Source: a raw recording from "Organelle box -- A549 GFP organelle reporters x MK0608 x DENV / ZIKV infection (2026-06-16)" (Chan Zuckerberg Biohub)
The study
Live human lung adenocarcinoma A549 cells carry one GFP organelle marker and one mCherry virus reporter per well. They are left uninfected or infected with dengue or Zika virus, with the antiviral MK-0608 (blocks viral genome replication) or its solvent DMSO.

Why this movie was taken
It is one of 9 fields of well A2, the uninfected, vehicle-only control for the dengue wells; fields may overlap and are not independent replicates. Top left: GFP-TOMM20, mitochondrial outer membrane (maximum projection, perhaps not the cells' full depth). Top right: label-free phase, one plane. Bottom left: mCherry pAL40, dengue sensor; from general knowledge, not the record, such sensors sit in the endoplasmic reticulum and move to the nucleus when cut by viral protease. Bottom right: merge, GFP green, mCherry magenta. 0.353 µm per pixel. Four frames, at 0, 6, 12 and 18 h after the first; cells can move, divide or detach unseen between them. Fixed contrast, gamma 0.7; bright parts may saturate. No bleaching, drift or focus correction.

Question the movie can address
Without virus or drug, how do the mitochondria, the sensor's distribution and the cells themselves look over 18 h, and does anything change?

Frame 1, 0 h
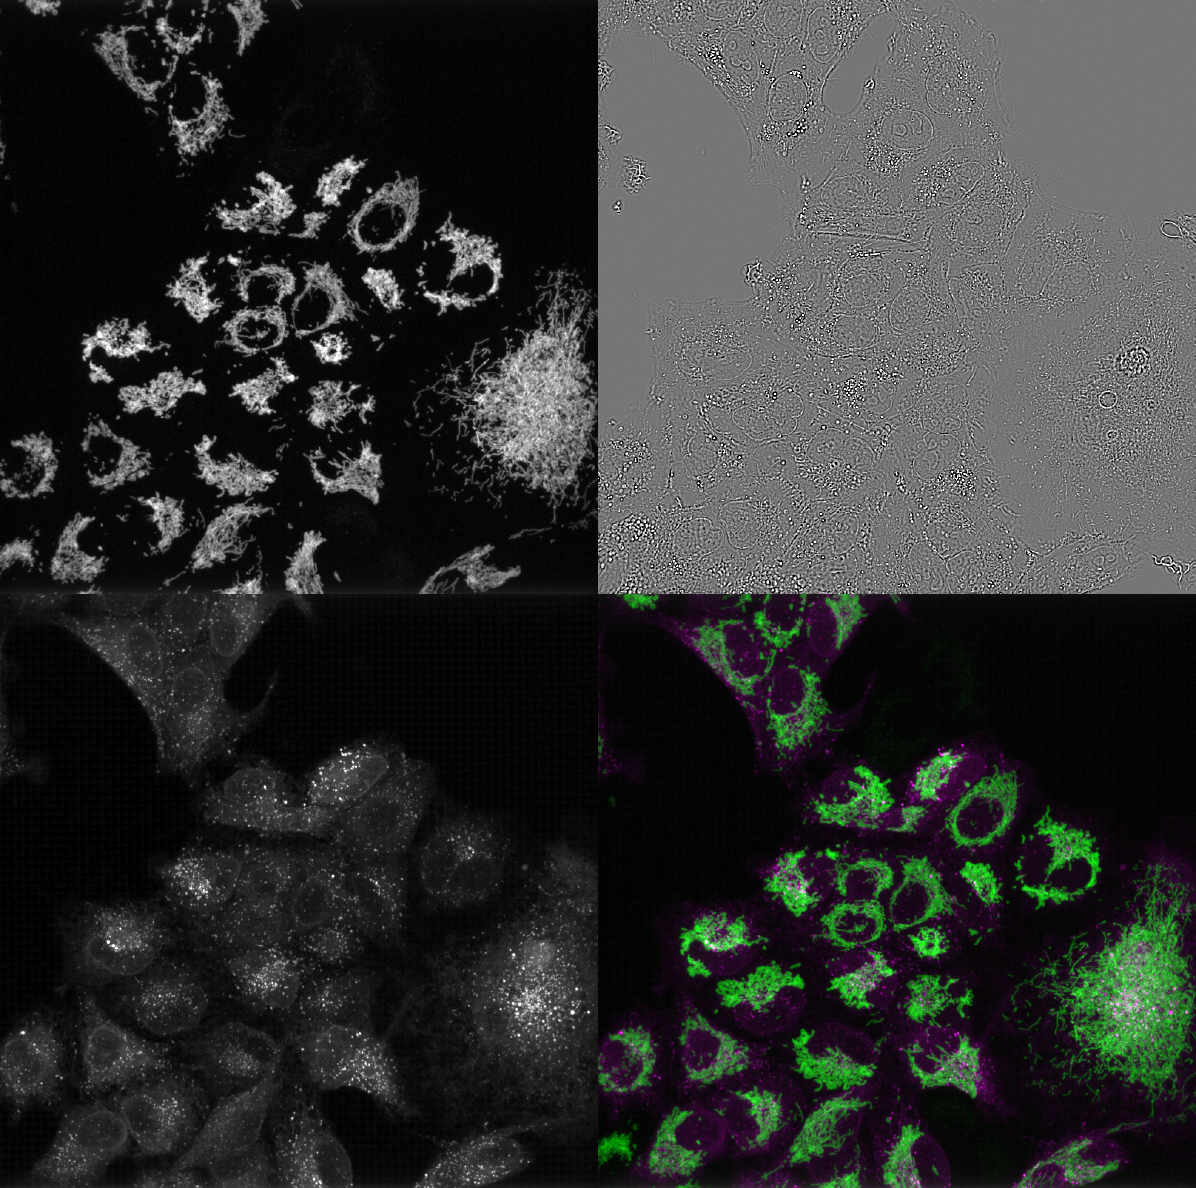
These A549 cells are growing as an epithelial sheet with no virus or drug, so they set the baseline against which dengue-driven changes would be judged. TOMM20, an import receptor in the mitochondrial outer membrane, outlines mitochondria that normally fuse, divide and travel along microtubules. The mCherry sensor tests for viral protease: in a published design, cleavage frees an ER-anchored reporter to enter the nucleus [PMC9640912]; pAL40 probably works likewise.

At the start the cells look healthy, spread and mostly in contact. Most gather their mitochondria into a dense cap on one side of the nucleus, while some ring it, and threads and short pieces coexist, as expected when fusion and fission are both active. One broad cell already holds two adjoining nuclei. A very large cell at the sheet's edge instead radiates long filaments through a broad cytoplasm; it may be polyploid or senescent-like, but DNA content is not measured. Over it, a smooth, mCherry-positive oval coincides with coarse granules in phase, perhaps a dying cell or debris on or inside it.

The sensor fills the cytoplasm faintly, traces some nuclear rims and is dimmer inside nuclei, consistent with uncleaved protein. Its bright puncta, often near the mitochondria, may be lysosomes holding acid-resistant mCherry, or aggregates. Phase also shows spread, almost reporter-free cells joining the main group to the upper one, so a dark nucleus is informative only in expressing cells.

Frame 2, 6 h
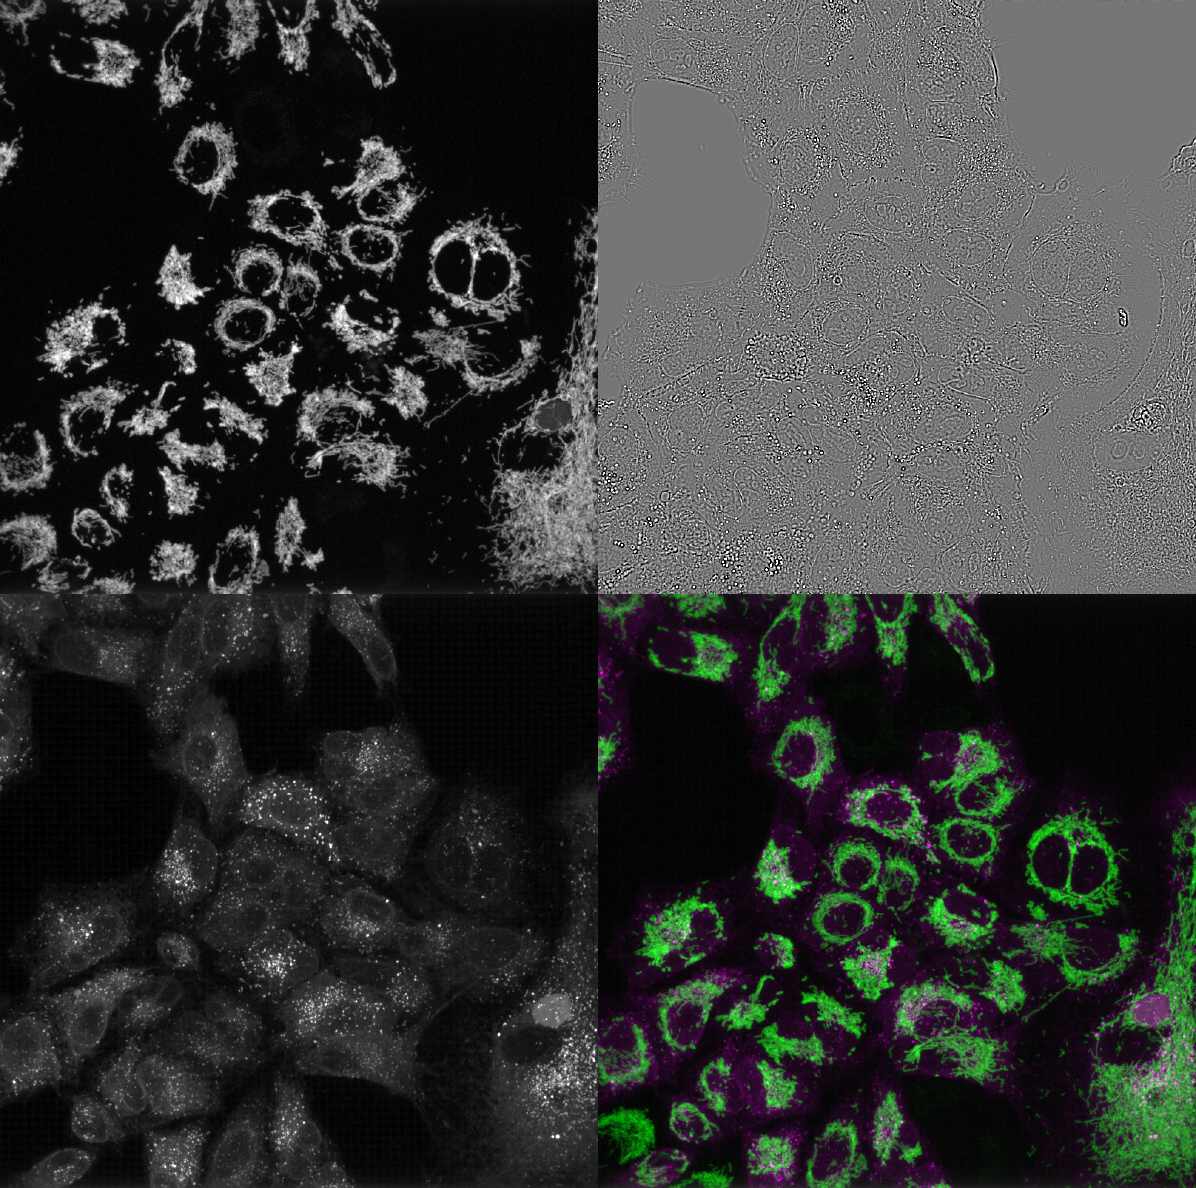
The epithelial sheet keeps remodelling without losing its healthy organisation. Cells have moved and changed neighbours, and marked cells now span the stretch between the upper and main groups that mostly reporter-poor cells occupied, although a central trio barely shifts. Bare substrate shrinks from about 18 to 13% of the field. More mitochondria-marked cells occupy the field, which fits proliferation, immigration or both; no division is caught.

TOMM20 still outlines threads and short pieces, with no general fragmentation. More cells now ring their nuclei with mitochondria, probably as they spread or reorient. The binucleate cell has spread, and its mitochondria now encircle both nuclei and fill the seam between them; failed cytokinesis or fusion could have made it, but before filming. Another cell has lobes of nucleus beside one mitochondrial mass, so irregular nuclei are not unique to it.

The sensor remains cytoplasmic and punctate without a general nuclear shift, as expected without viral protease. The giant cell has shifted, exposing a sensor-poor probable nucleus with prominent nucleoli. Beside it, the granular oval, about 130 µm² in area, is smoothly bright in both fluorescence channels, and the giant cell's mitochondria curve around it: possibly an engulfed dying cell or autofluorescent debris, and poor evidence for sensor cleavage because GFP-TOMM20 should not enter a nucleus.

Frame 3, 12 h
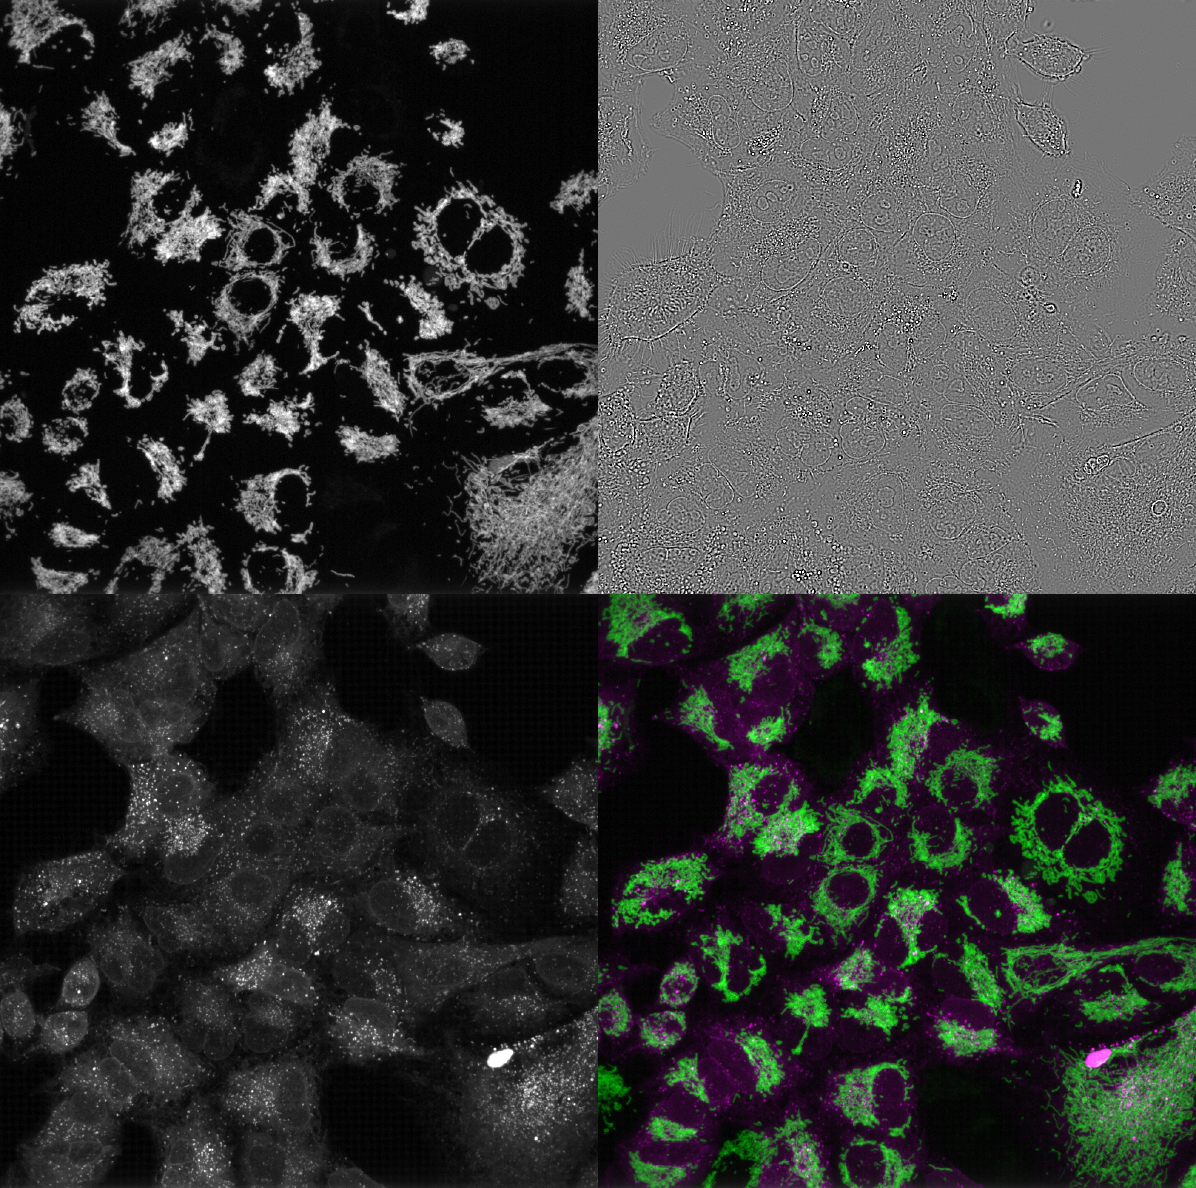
The uninfected sheet keeps rearranging, and cells have pushed into the gap on its left flank, which falls from about 2,500 to 500 µm². A broad cell on that margin has drawn in, leaving a comb of retraction fibres on the bare substrate, so individual cells retract even as the gap narrows. TOMM20 still marks threads and short pieces, but fewer nuclei are ringed by mitochondria than at 6 h, so the shift toward rings was probably fluctuating cell organisation. A stretched area beside the giant cell now carries long, aligned mitochondria.

The binucleate cell still has two nuclei with mitochondria between them, favouring a lasting binucleate state over a briefly caught division. Two pairs of small, compact cells, one outside the sheet and one within it, could be recent daughters, though newly arrived or contracting cells would look similar.

The sensor shows no general move into nuclei. Compact cells look more evenly filled, probably because thick cytoplasm overlies the nucleus. At the giant cell's edge the oval has probably condensed into a body about 40 µm² across its face, with mCherry now saturating. Its smooth GFP signal persists and is brighter than at 6 h, so loss of GFP in an acidic compartment is not evident. Concentration as debris shrinks could explain both channels; its identity is unproven.

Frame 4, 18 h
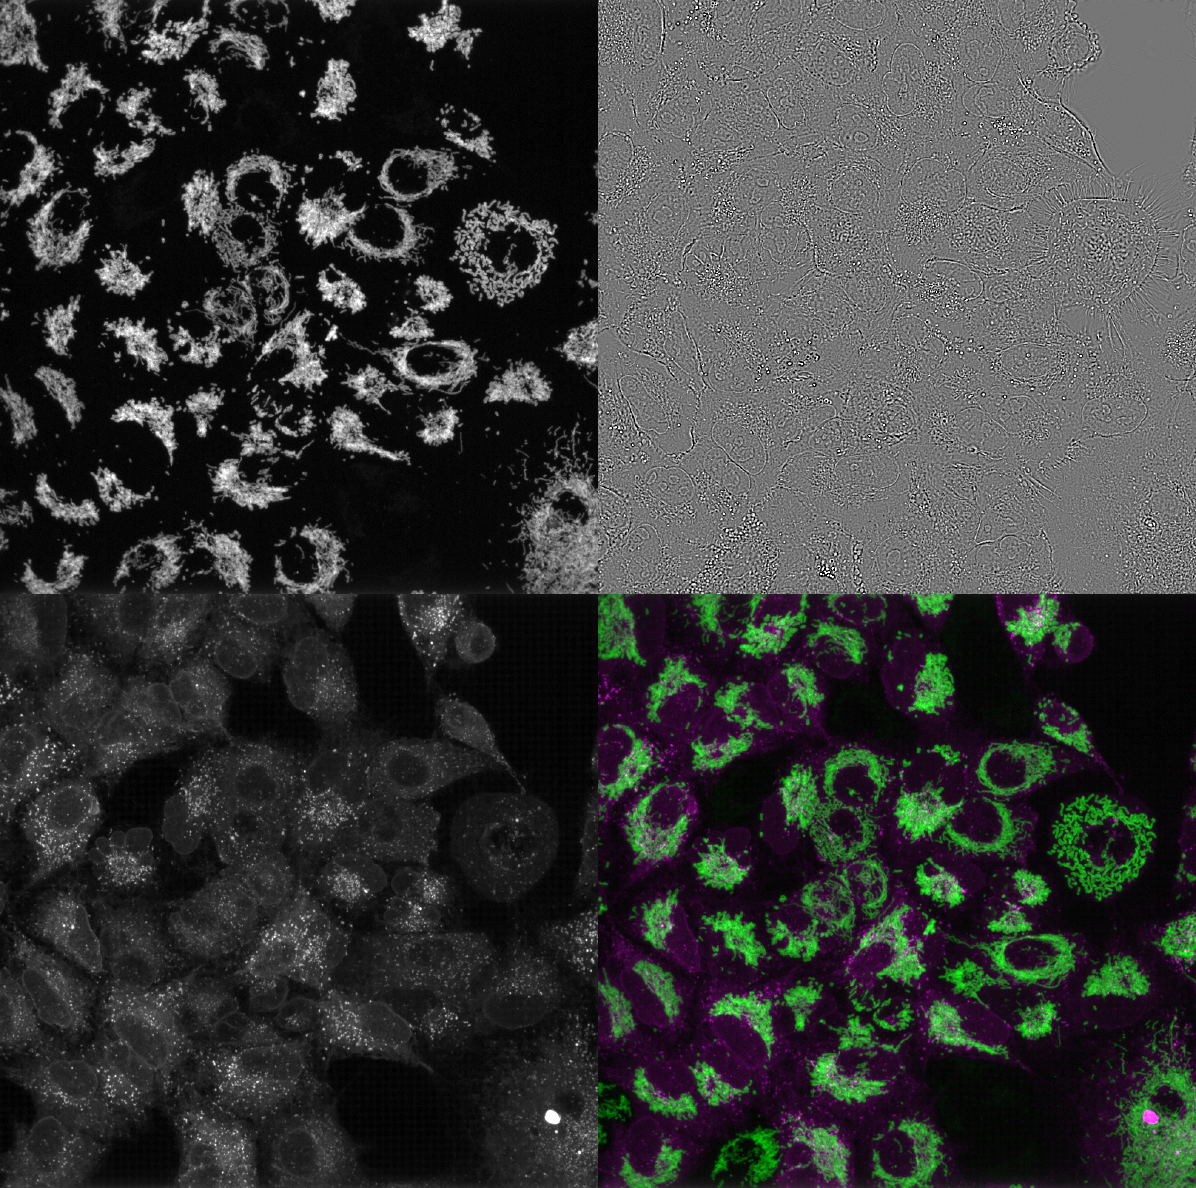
The uninfected sheet is still spreading, and it now covers the left-flank gap. The binucleate cell has probably rounded for mitosis into a broad disc. Retraction fibres radiate from its rim, the two nuclear outlines are gone, and TOMM20 marks short, separated pieces around a centre the sensor partly avoids. A rounded cell in another field of this well shows the same combination. In dividing cells generally, DRP1 drives such fragmentation and the nuclear envelope breaks down [PMC8595210]. Chromosomes are unlabelled, so contraction or early detachment remains possible.

Elsewhere, mitochondria keep their mix of caps, rings and threads. A central adjacent pair with fine, filamentous networks could be daughters, but it resembles the fine-networked central cells seen earlier. One cell's nucleus is split into several sensor-rimmed lobes beside a single mitochondrial mass, possibly after an abnormal division. The stretched area's long mitochondria are gone; a cell nearby wraps similar filaments around its nucleus.

The bright mCherry body has travelled with the giant cell, shrunk to about 20 µm² and lies near its nucleus, favouring engulfed or firmly attached material; GFP signal still overlaps it. Across 18 h, the sensor shows no general nuclear shift and mitochondria no population-wide collapse.

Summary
Uninfected A549 cells maintain an epithelial sheet by adhering, migrating and probably proliferating, while their mitochondria fuse, divide and are repositioned along microtubules. At 0 h the sheet had gaps, reporter-poor cells already linked its upper and main groups, and most cells held TOMM20-marked mitochondria in a cap beside the nucleus. By 6 h cells had changed neighbours and more often ringed their nuclei with mitochondria. By 12 h rings were fewer, so these layouts probably fluctuate with cell shape. Bare substrate fell from about 18% of the field at 0 h to 3% at 18 h as the left-flank gap closed, with more marked cells through division, immigration or both. One cell that held two nuclei from 0 to 12 h had rounded by 18 h, probably for mitosis. With no viral protease expected, the sensor stayed mainly cytoplasmic and punctate, consistent with uncleaved, probably ER-held protein. A giant, possibly polyploid cell persisted at the sheet's edge throughout.

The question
The movie answers this partly. All four frames show mitochondria as mixed threads and short pieces, without population-wide fragmentation or collapse, and the sensor without a general nuclear shift: it stayed dimmer over sampled nuclei than in the mitochondria-rich cytoplasm (median ratio about 0.6 at every time). In an infected, vehicle-treated field of the same experiment it fills most nuclei by 18 h, so the sensor can respond. What changes is the sheet: cells rearrange, shift the balance of caps and rings, and fill space, with the left-flank gap shrinking most between 6 and 12 h. The one striking mitochondrial change, in the rounded cell at 18 h, has a likely mitotic explanation. Six-hour gaps hide divisions, deaths and brief responses. Dim or sensor-poor cells cannot report reliably, and compact cells can look evenly filled. One control field cannot establish how dengue or the drug affects mitochondria.

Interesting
1. The binucleate cell probably entered mitosis. Its two nuclei persisted from 0 to 12 h; by 18 h it had rounded, with retraction fibres and short, separated mitochondria. It may have failed an earlier cytokinesis yet kept cycling; in other human cells, binucleate cells do divide, sometimes multipolarly [PMC5355243]. I am moderately confident. A histone reporter imaged every few minutes would distinguish mitosis from detachment and could show multipolar spindles or tetraploid daughters.

2. The giant cell may have engulfed a dead cell. A granular, mCherry-positive oval already present at 0 h was bright in both channels at 6 h and probably became the mCherry-saturated body at 12 and 18 h, shrinking from about 130 to 20 µm² between 6 and 18 h. GFP signal persisted, so acid quenching is not shown; concentration of debris or autofluorescence could explain both channels. Confidence is low to moderate. Frequent z-stacks with a lysosomal dye and an unlabelled-cell control would test uptake and autofluorescence.

3. Sensor puncta vary greatly between cells and often cluster near mitochondria. They may be lysosomes accumulating mCherry, which resists acid quenching [PMC3931630] and could affect sensor scoring. Confidence is moderate; LAMP1 co-labelling and bafilomycin would help separate lysosomes from aggregates.

